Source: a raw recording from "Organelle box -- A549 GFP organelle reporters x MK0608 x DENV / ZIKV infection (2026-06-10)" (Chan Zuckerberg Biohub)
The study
Live A549 human lung adenocarcinoma cells carrying one GFP organelle marker and one mCherry virus reporter are imaged with or without dengue or Zika virus, and with MK-0608 (an inhibitor of viral genome replication) or its solvent DMSO.

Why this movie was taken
It is one of 16 fields of the dengue + DMSO (vehicle) condition for this marker; the others are dengue + MK-0608 (30 uM) and uninfected with DMSO or MK-0608. Top left: GFP-SEC61B (endoplasmic reticulum), maximum projection that may not span the whole cell depth. Top right: label-free phase, one plane. Bottom left: mCherry pAL40, a dengue infection sensor; from general knowledge, not the record, such sensors are anchored in the ER and designed to move to the nucleus once the viral protease cuts them. Bottom right: merge, GFP green, mCherry magenta. Spinning-disk confocal, 0.352 µm per pixel, fluorescence reduced in size, gamma 0.7, fixed contrast; bright parts can saturate. Only 4 frames, at 0, 6, 12 and 18 h after the first; filming began a few hours after virus was added (exact time and dose not given). Cells may move, divide or detach unseen between frames. No bleaching, drift or focus correction. The field was not chosen for what it shows.

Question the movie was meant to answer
Do the distribution and brightness of the sensor and of the ER marker, and the look of the cells, change over 18 h in dengue-exposed cells without the antiviral, and if so when and in which cells?

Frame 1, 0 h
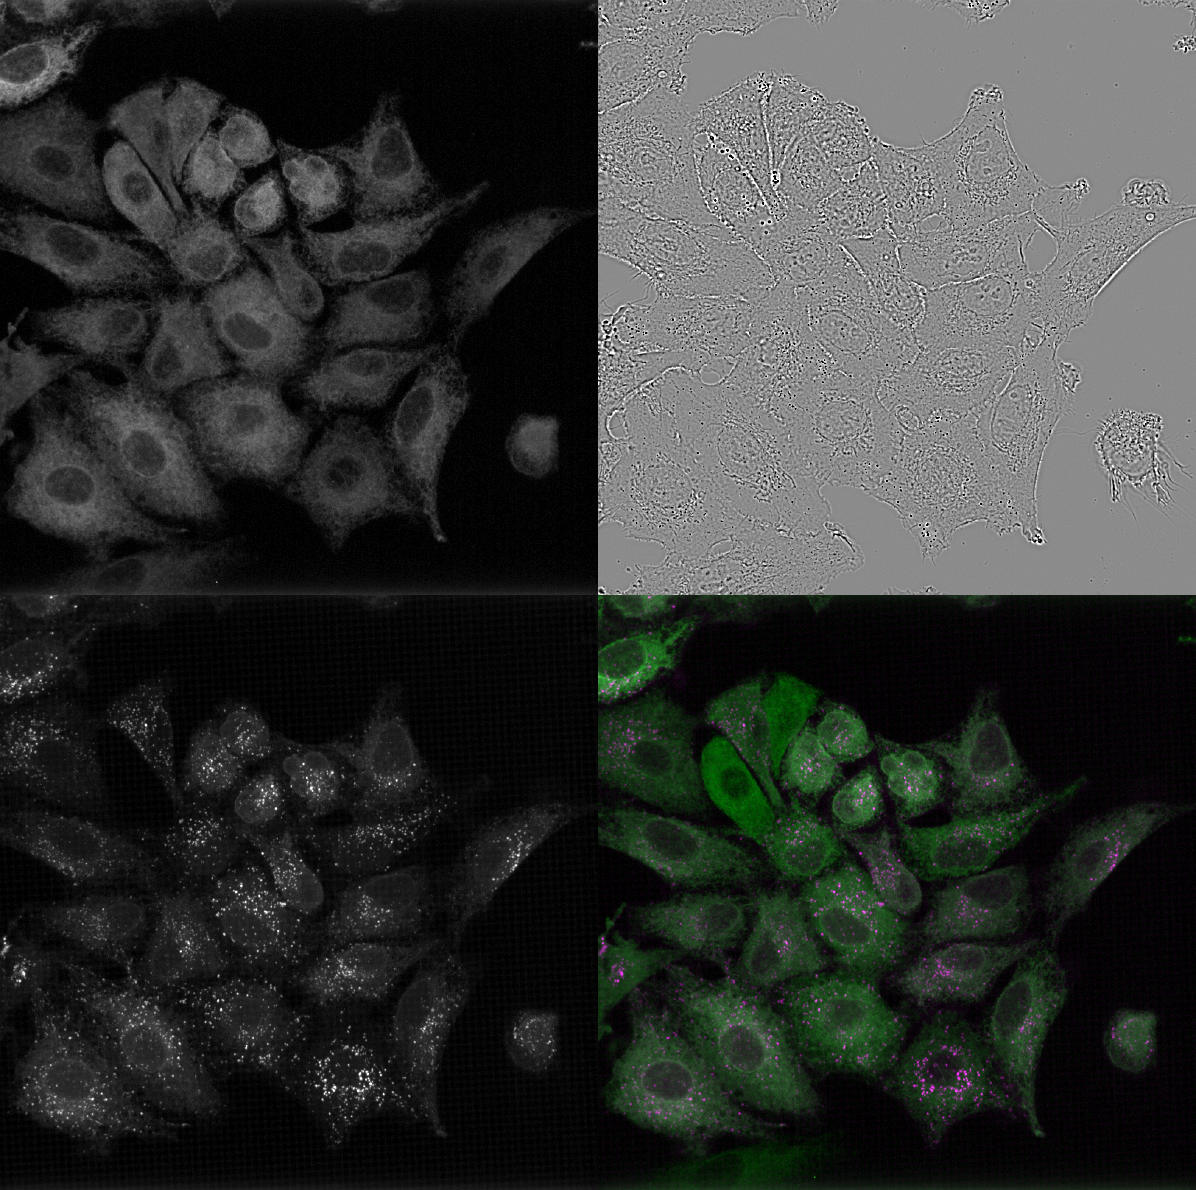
These A549 lung epithelial cells carry two readers of the endoplasmic reticulum, the membrane where dengue translates its polyprotein, copies its RNA and assembles virions. SEC61B, a translocon subunit, marks the ER itself. The sensor is expected to sit on that membrane until the viral protease NS2B-NS3 cuts it, freeing mCherry to enter the nucleus. With only DMSO present, genome replication is unchecked, so the movie asks which cells build up enough protease to switch, and whether their ER and shape then change.

At this point no cell shows clear sensor activation: nuclei are no brighter than the surrounding cytoplasm, where mCherry forms a faint haze and many puncta. Uninfected cells of this line carry the same puncta, so they do not report virus; they are probably sensor clusters or mCherry persisting in lysosomes, where its fluorescence is known to survive (PMC3931630). One cell at the colony's lower edge has especially large ones ringing its nucleus. SEC61B outlines most nuclear envelopes and a fine network reaching the cell margins, so ER organisation looks ordinary. In the upper cluster, two cells flanking a slender sensor-bearing one have SEC61B but almost no sensor, so they could be infected without reporting it. Most cells are well spread; several compact ones, one with a lobed nucleus, may be recent daughters, and one isolated, rounded cell trails retraction-like fibres. An uncut sensor does not exclude early infection.

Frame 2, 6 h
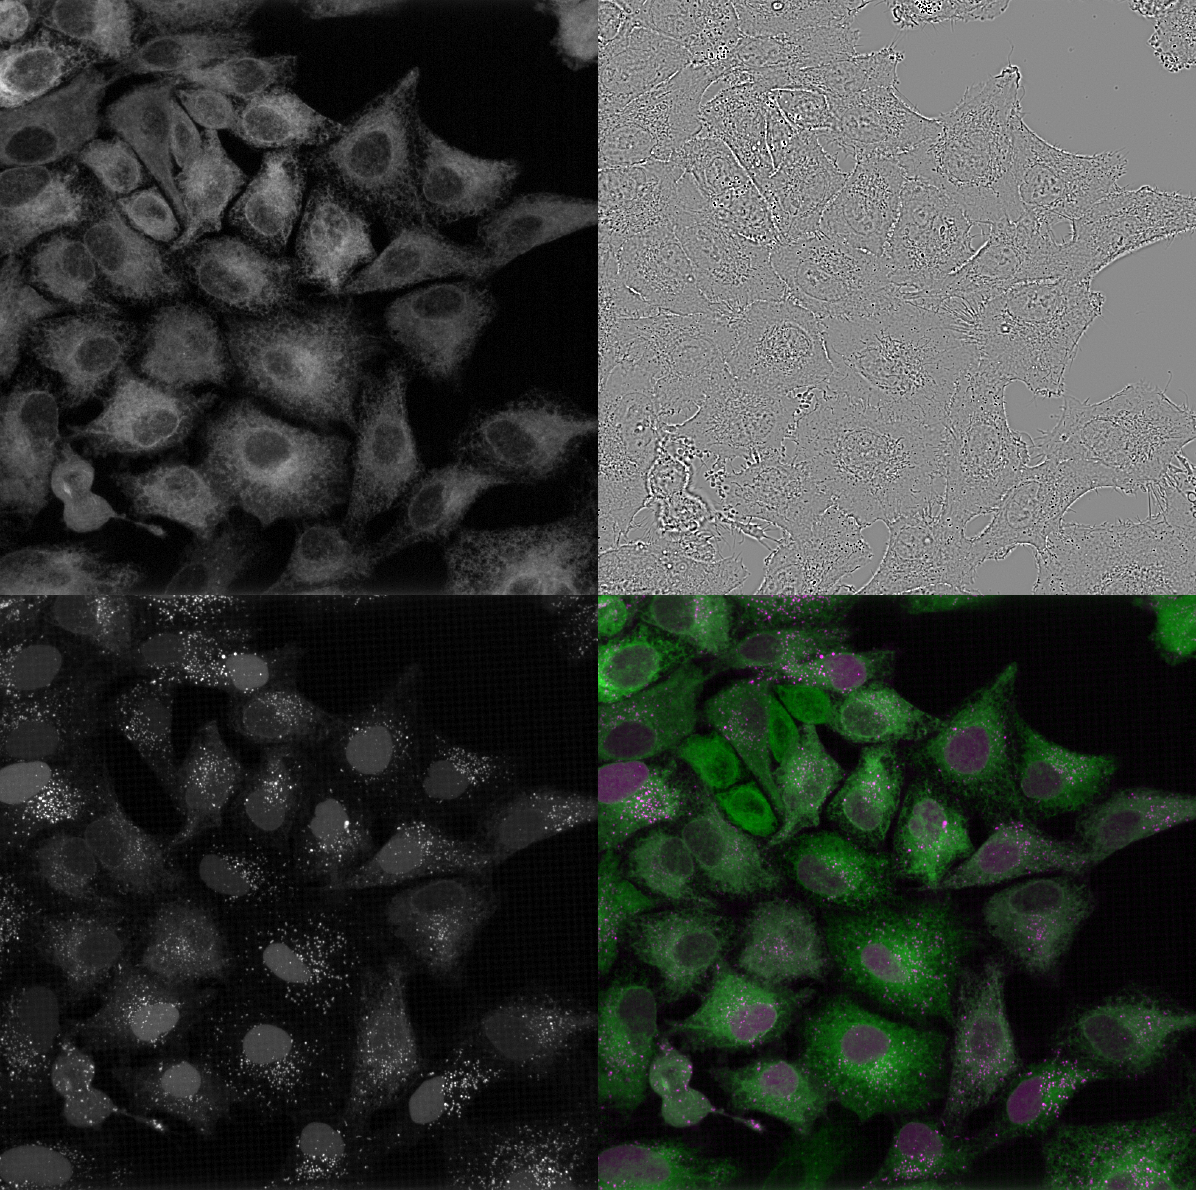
Dengue protease has probably become active in many of these cells: mCherry now fills more than a dozen nuclei that were no brighter than their cytoplasm at 0 h. In the two large cells at the colony's centre, the cytoplasmic haze is low around the bright nuclei, as expected if cutting releases the ER-anchored pool. Their puncta persist, so that mCherry is probably not readily released. Neighbours with dim nuclei are uninfected, below threshold or at an earlier stage. Onset on this scale within six hours fits many cells infected by the original inoculum, since dengue usually needs about a day to release progeny and spread.

SEC61B still forms nuclear rims and peripheral networks in switched cells. Some have brighter perinuclear ER, possibly early remodelling, but unswitched cells vary too. Four small sensor-poor cells now occupy the place of the original two, so both probably divided unseen. A rounded, two-lobed body at lower left, with no clear nuclear mCherry, could be dividing or retracting cells.

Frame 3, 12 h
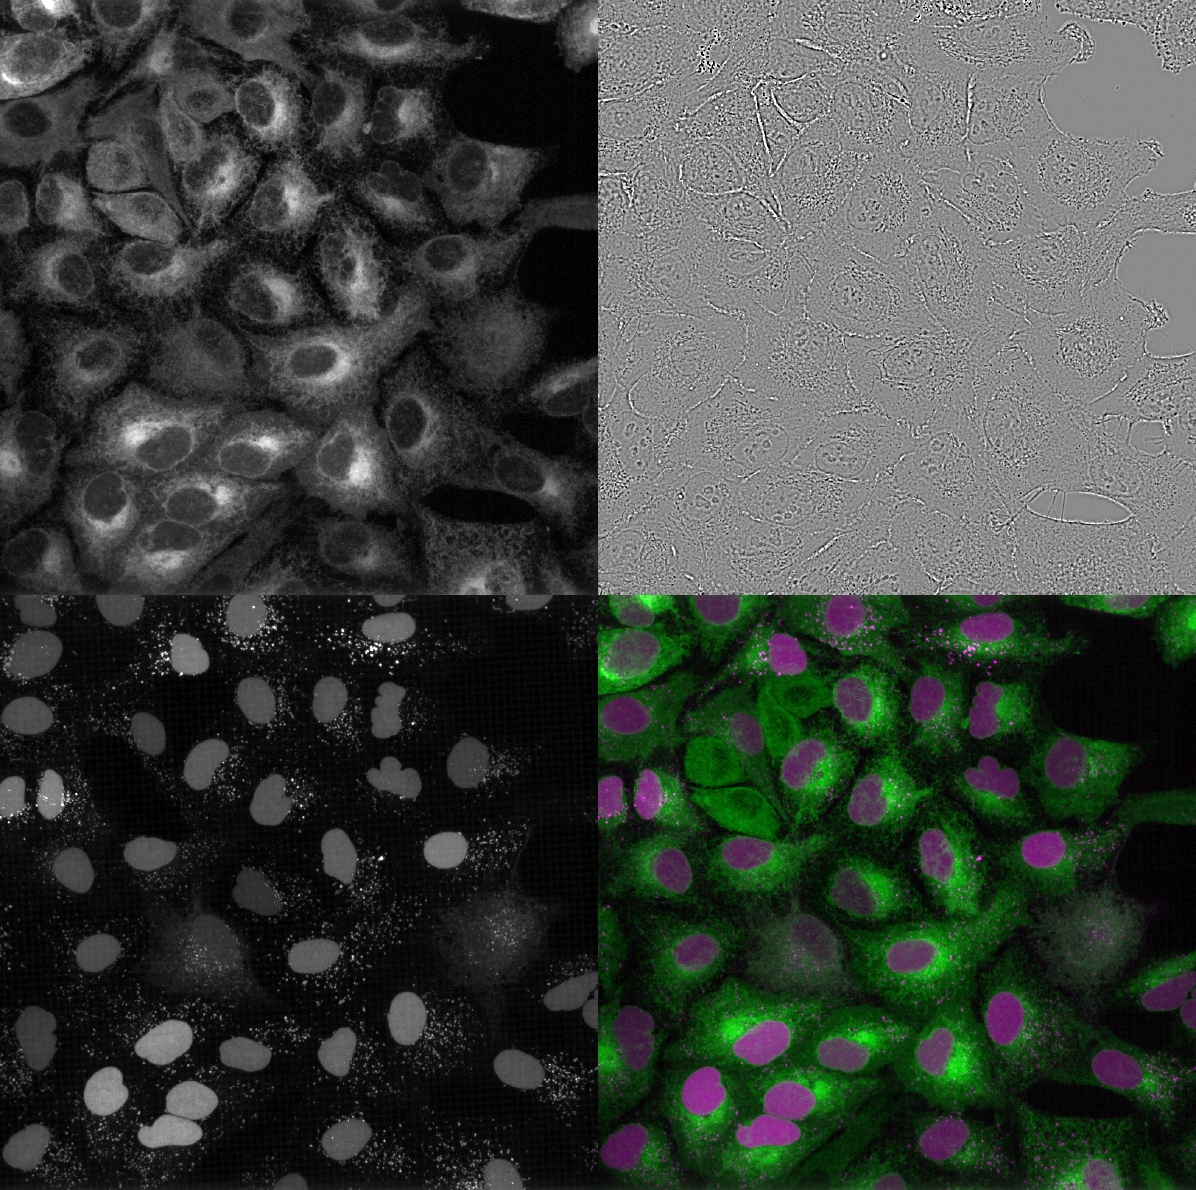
Dengue protease has now probably crossed the sensor's threshold in nearly every cell that can report it. mCherry fills almost all of nearly forty visible nuclei, and cytoplasmic haze has largely gone, leaving puncta. Such near-complete switching probably reflects staggered progress of one initial infection more than spread; in another dengue reporter line nuclear signal began about 8 h after infection and was half-maximal near 14 h (PMC9640912). Two cells still keep haze. The one left of centre is probably caught mid-switch, because mCherry fills its nucleus evenly and slightly above the haze. The one near the right-hand gap shows no filled nucleus, so it is uninfected or lagging further.

The ER has reorganised too: in many switched cells SEC61B gathers into a bright mass on one side of the nucleus, often against a flattened or indented nuclear face, while a fainter network remains outside. The brightest ER rises from about 3.4 to 5.4 times the typical level. This fits the perinuclear ER concentrations in which flaviviruses replicate (PMC10754076), though replication sites are too small to resolve here. Both hazy cells and the four sensor-poor cells lack the mass, as do uninfected cells at this time, linking it to advanced infection. Several nuclei are lobed, but lobed nuclei also occur without virus, so infection need not be the cause. Phase shows most cells still spread and attached, without widespread death.

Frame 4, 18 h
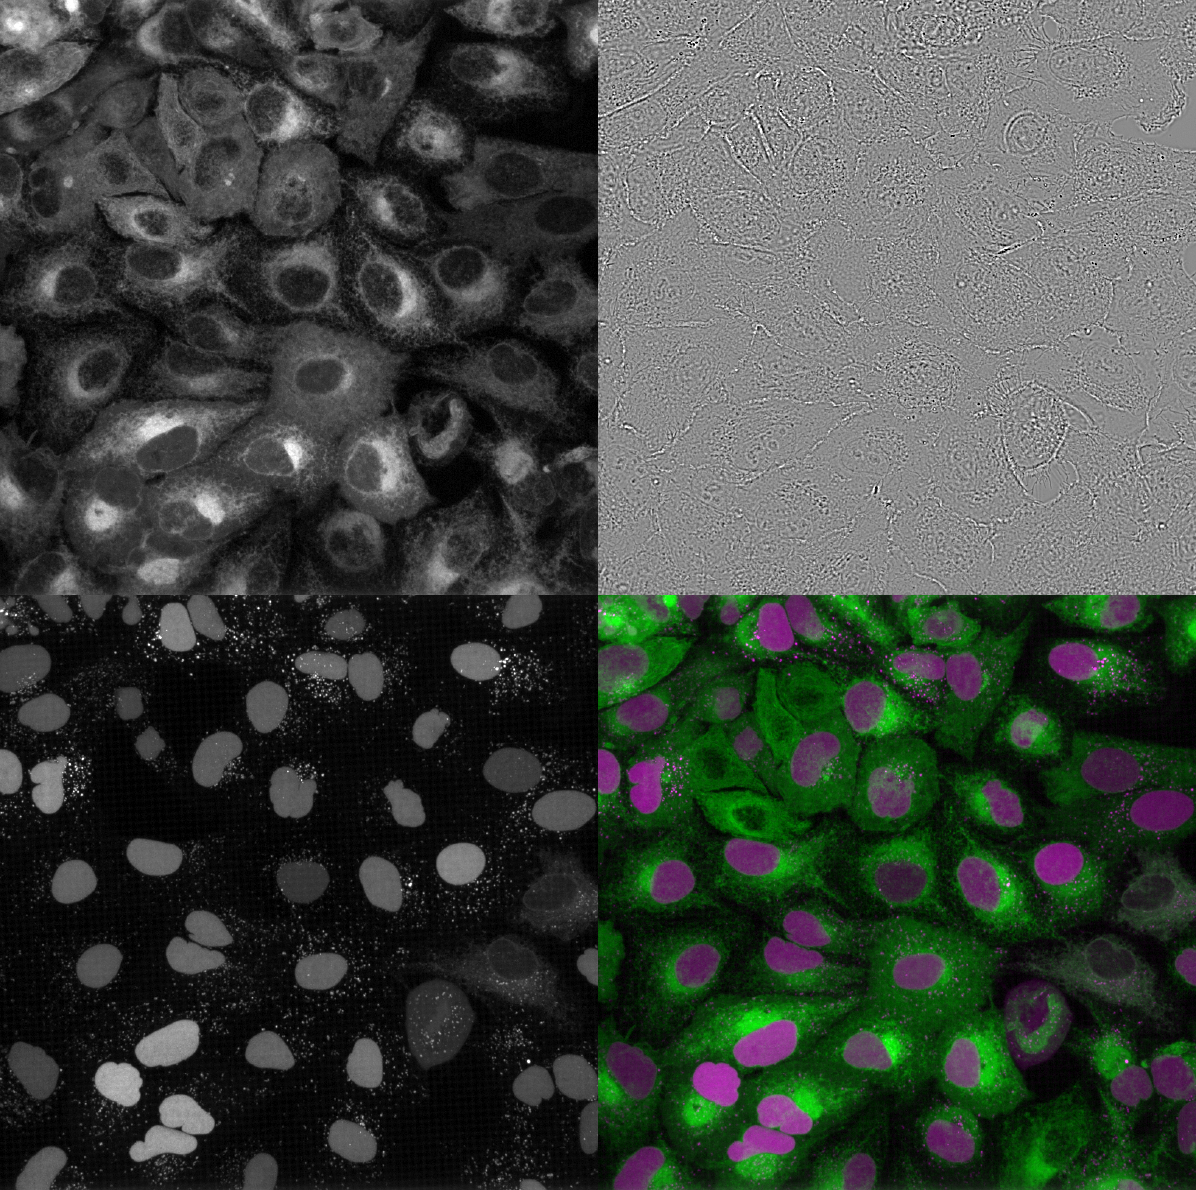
Dengue protease activity has now probably run to completion in the cell caught mid-switch. Where that hazy cell left of centre sat, two adjacent cells have mCherry-filled nuclei and little haze, so it probably divided while finishing the switch. The right-hand cell also seems to have divided: two cells there keep sensor in the cytoplasm and nuclear rim around dark nuclei, so they lack detectable cutting.

Switched cells can evidently still enter mitosis. In the upper cluster, the slender cell that had one moderately filled nucleus at 12 h is replaced by two small filled nuclei. Near the lower gap, a cell has rounded up with fibres at its edge; mCherry fills it and SEC61B forms a crescent, as expected after nuclear envelope breakdown, though dying is possible. Its total mCherry is within about 10% of that in the bright nucleus seen there at 12 h, supporting release of a nuclear pool.

The ER response diverges. SEC61B masses stay compact or brighten in several lower and right-hand cells, but the large central cell's has dimmed by about a third. Two switched cells in the upper cluster have lost theirs almost entirely: their brightest ER has about halved and SEC61B spreads evenly, with little visible network, while an adjacent cell keeps both. The loss is therefore local to certain cells, perhaps ER breakdown, vesiculation or a cell-cycle change. One sensor-poor cell now has brighter perinuclear ER, perhaps unreported infection. Most cells stay attached, and neighbours occupy much of the open space.

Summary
Dengue translates, replicates and assembles on the ER, and its protease NS2B-NS3 should free the ER-anchored sensor so that mCherry enters the nucleus. At 0 h the sensor formed cytoplasmic haze and puncta, no nucleus was clearly bright, and SEC61B showed ordinary nuclear rims and networks. By 6 h more than a dozen nuclei held mCherry while neighbours remained dim, so infection probably progressed at different speeds in different cells. By 12 h nearly every cell with detectable sensor had switched and lost most of its haze, one was mid-switch and one lagged, and many had SEC61B massed beside the nucleus. By 18 h the mid-switch cell had apparently divided and finished, while the laggard's apparent daughters kept sensor around dark nuclei. SEC61B masses stayed compact in some cells, dimmed in the large central one and nearly vanished in two upper cells whose ER became even. Most cells stayed attached and the layer grew denser, so infection had not caused widespread death.

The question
Yes, the sensor changes clearly: it is cytoplasmic at 0 h, nuclear in many cells at 6 h, and nuclear in almost all sensor-expressing cells at 12 and 18 h. Its loss from the cytoplasm argues for relocation rather than simply more expression. In an uninfected DMSO field it stayed cytoplasmic for 18 h, so switching is tied to virus. In two dengue + MK-0608 fields switching came later but had reached many or most nuclei by 18 h, so the sensor can switch despite the drug, through protease from incoming genomes or incomplete inhibition. ER change is clear by 12 h in many, but not all, switched cells: the brightest SEC61B rises from about 3.4 to 5.4 times the typical level, with no such rise in the uninfected or MK-0608 fields. That links the masses to unrestrained replication. Cell shape changes little beyond crowding and occasional rounding. Timing is known only to within six hours, tracking is uncertain, sensor-poor cells cannot report, and few control fields were compared.

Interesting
First, sensor switching and ER massing separate: MK-0608 cells can have filled nuclei without dense SEC61B masses. A little protease may be enough to cut the sensor, whereas the mass may need abundant viral proteins or more time. Confidence is moderate; staining for NS3 and dsRNA at matched nuclear mCherry, with later MK-0608 frames, would test it.

Second, at least three switched cells lose part or nearly all of a SEC61B mass between 12 and 18 h, two of them with their visible network, while neighbours keep theirs. This might be late ER breakdown, vesiculation, approaching mitosis or, less likely given the neighbours, ER leaving the projected depth. The change is clear, the cause is not; frequent full-depth imaging with a second ER marker and a DNA stain would separate these.

Third, switched cells apparently still divide: one filled nucleus became two, and a rounded cell held about as much mCherry as the nucleus seen there before. Infection could thus pass to daughters without new virus entry. Confidence is moderate because divisions fell between frames; lineage tracking with viral RNA staining would show it. Lobed nuclei, by contrast, also appear in uninfected and MK-0608 cells, so they are not specific to this infection.

